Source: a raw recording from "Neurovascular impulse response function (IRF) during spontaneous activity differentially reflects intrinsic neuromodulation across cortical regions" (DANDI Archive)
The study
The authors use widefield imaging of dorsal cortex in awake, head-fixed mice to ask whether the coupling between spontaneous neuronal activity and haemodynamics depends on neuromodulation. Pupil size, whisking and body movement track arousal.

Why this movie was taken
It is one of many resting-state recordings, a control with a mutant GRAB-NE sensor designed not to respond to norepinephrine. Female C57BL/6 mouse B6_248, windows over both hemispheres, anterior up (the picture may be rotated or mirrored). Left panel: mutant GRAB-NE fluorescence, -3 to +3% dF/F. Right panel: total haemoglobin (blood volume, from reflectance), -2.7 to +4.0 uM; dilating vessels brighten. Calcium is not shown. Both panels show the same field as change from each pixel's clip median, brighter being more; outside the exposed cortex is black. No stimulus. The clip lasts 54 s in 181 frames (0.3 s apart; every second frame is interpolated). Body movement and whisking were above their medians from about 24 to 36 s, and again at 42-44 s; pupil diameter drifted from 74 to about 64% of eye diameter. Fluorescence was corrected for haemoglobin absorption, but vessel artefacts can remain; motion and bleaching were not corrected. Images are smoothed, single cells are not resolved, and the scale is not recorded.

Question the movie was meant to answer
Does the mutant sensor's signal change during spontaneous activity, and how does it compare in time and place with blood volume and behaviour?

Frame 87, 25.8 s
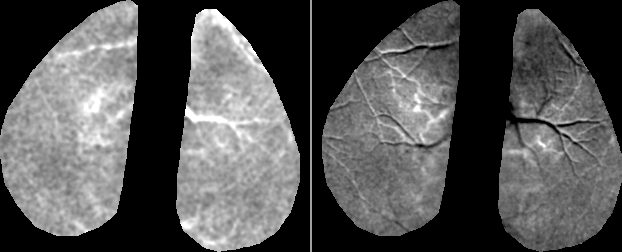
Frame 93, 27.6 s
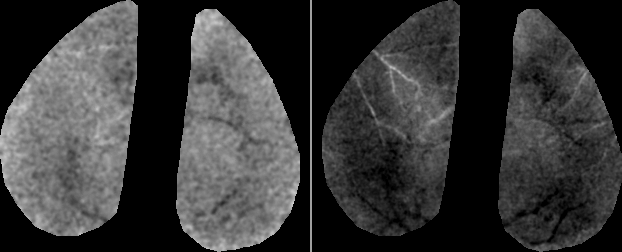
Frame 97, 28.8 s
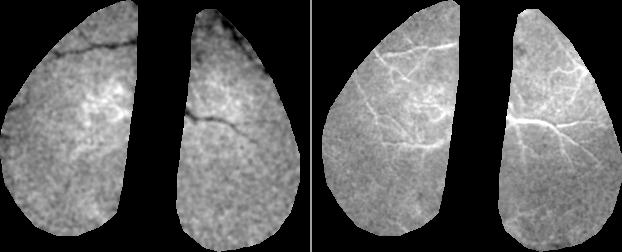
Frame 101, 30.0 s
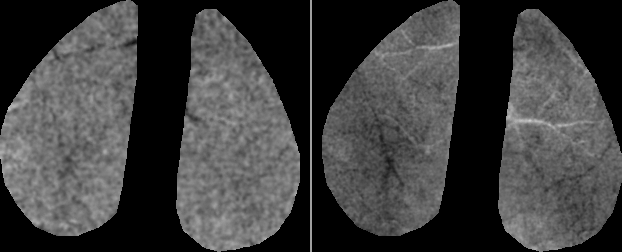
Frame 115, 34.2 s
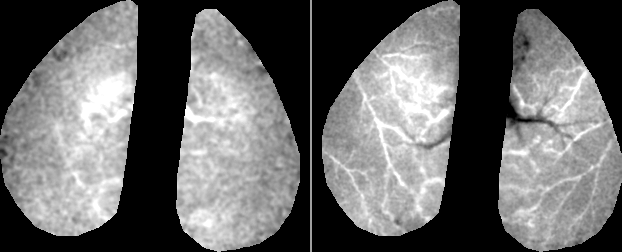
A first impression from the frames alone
Arterial filling retreats from the distal medial end toward the lateral root in two episodes, and can begin at the medial end. Seen: at 25.8-26.1 s the medial tortuous arteries are the most blood-rich, but by 27.6 s the extra blood is mainly in the straight trunks near the lateral margin. The same retreat follows the larger filling: medial loops and tissue dominate at 34.2-35.4 s, and the lateral trunks are the last clear remnant at 36.3-36.9 s, still faint at 38.4 s. At 49.2 s the medial loops fill while the lateral trunk that should feed them does not stand out. A pressure pulse entering through the trunk should not favour the far end. Established: dilation can be conducted upstream along endothelium and smooth muscle from active tissue to pial arteries. Inference: dilation starts in the medial network, recruits upstream trunks, and tone returns distally first. The medial arteries could instead be fed from the anterior cerebral side through anastomoses, which would make the midline end proximal. The notes describe the remnants but not this repeated order.

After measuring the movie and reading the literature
Brain artery swelling starts and fades medially first
In some but not all artery traces from awake mice, extra blood in brain-surface arteries appeared first towards the midline, reached the trunks entering from the side up to a second or more later, and faded in the same order, a pattern that fits widening spreading back towards the feeding arteries but does not prove it.

Untested first: flow direction, vessel diameter, calcium and scale are missing, so conduction along the artery wall is inference. The offset half of the claim partly fails its own control: against a whole-hemisphere background it weakens in this movie and reverses in B6_251.

What is seen is an order. When this mouse began to move at about 24 s, the left antero-lateral artery filled from its tortuous medial part (half-maximum 25.2 s) to its lateral root (26.3 s), and lost contrast in that order (27.3, then 29.0 s). The second trunk agrees, though its off-vessel null is not clean. The offset order survives removal of the motion-affected frame. The second filling is clipped, up to 95% of samples in a segment at 34.8 s, so it adds little. The medial-only filling at 49.2 s is real but small.

Over ten traces, four movies and three mice, 17 artery-episodes were fitted. Both slopes are usually medial-first (15/17 each), but only 7 onsets, 9 offsets and 5 pairs reach uncorrected p<0.05, with non-independent bins. Two of three other movies contain a trace with both orders; B6_247 has each order in a different event. Two episodes have the opposite sign, and the right-hemisphere arteries of this mouse are never significant.

One anatomical point changes the wording. The artery continues from the lateral root to a thick branch at the midline, probably a middle-to-anterior cerebral anastomosis (inference). The medial end may be another root.

Conducted dilation is the best account (about 60%). Laterally, the artery rises before its own tissue (26.3 v 29.8 s; 41.9 v 43.5 s in B6_251), whereas A's medial artery and tissue rise together. Against it, tissue onset is itself medial-first in several traces, and slopes differ severalfold between events, so no single speed holds. Local tissue timing and filling from the anterior cerebral side remain at about 15% each.

Evoked retrograde propagation in total haemoglobin is already published in awake mice at about 1.6 mm/s (PMC7481125), and its endothelial basis is known (PMC12337775). What may be new is a spontaneous, movement-linked example with a same-direction offset; I saw no position-ordered offset in the passages read. The dataset record does not mention it, and the paper could not be found. Median subtraction and interpolation cannot make the lag, but 0.6 s sampling, clipping and short excerpts limit it. Verdict: a partly confirmed new case of a known kind.

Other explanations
(1) Local tissue timing without conduction (about 15%): tissue onset is also medial-first in A, B and G (-0.44, -0.67, -0.36 s/10 px). Against: lateral arteries rise before their own tissue; in H tissue is ordered (-0.53) while the artery is flat; in F, and in both traces of 16137720, tissue onset is not significantly ordered although some artery slopes are. Needs calcium, absent here. (2) ACA-first filling or dilation (about 15%): thick midline branch joins the lateral root; G onset is earliest at the midline end (40.3 s); the 49.2 s event is strongest there. Against: only that the midline branch outlasts the middle in episode 1. Needs flow direction. (3) Background or vessel-size effect on offset (about 10% for the whole pattern, higher for offset): medial tissue stays bright, so flank subtraction can shorten medial vessel contrast; G reverses without it; amplitude and offset correlate in A and G (rho 0.6-0.8). Against: B has lower lateral amplitude yet later lateral offset. (4) Motion (under 5% for episode 1): frame 87 has antisymmetric lateral edges (0.39-0.45 uM), frames 89-93 do not, and offset survives dropping it. (5) Pressure pulse through the trunk: predicts trunk first or simultaneous; no pressure data.

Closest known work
Nearest opened: PMC7481125 (results to end read). Awake mice, sensory stimulus: total-Hb response travels retrogradely from arteriole to upstream pial artery at about 1.6 mm/s; diameter peak delay gives 1.15 mm/s. Same: retrograde order in total Hb in awake mice. Differs: evoked; speed from peak delays, no offset order along the vessel. PMC12337775 (passages): dilation spreads outwards along arteries from active cortex at about 4 mm/s in HbT, depends on endothelial Cx37/Cx40; slower onset and resolution in knockouts. Differs: evoked, no position-ordered offset in passages read. Not opened: PMC7935492, PMC6286957, PMC7556878 (locomotion dilates arteries). Left as new: an apparent spontaneous, movement-linked case across lateral-to-midline arterial connections, and a possible same-direction offset.

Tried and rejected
Whole-hemisphere background: offset weakens in A and B and reverses in G. Off-vessel traces carry 0.2-0.3 uM beside A and G without the order, but beside B one side keeps a medial-first slope in each episode (shift+8 episode 1: -0.48, medial amplitude 0.87; shift-8 episode 2: -0.58, amplitude 0.2-0.3), so that null is not clean for B. Trace B's end may overlap a vein and was shortened. Whole-recording lag is broad: A main best at +1.2 to +1.8 s, B main +0.6 s, G 0 to +0.6 s, 16137720 no clear delay (A best at 0 s). Hemisphere background was not run on C, D, E, F, H, K. Motion could not be registered. First script failed on an import. PROCESSING: per-pixel median subtraction is additive and cannot create a lag; interpolated frames were excluded; 0.6 s sampling makes the 1.1 s lag about two samples; smoothing mixes tissue into vessels; display clipping spoils episode 2; the 54 s excerpts give few events and cut off K's last one.

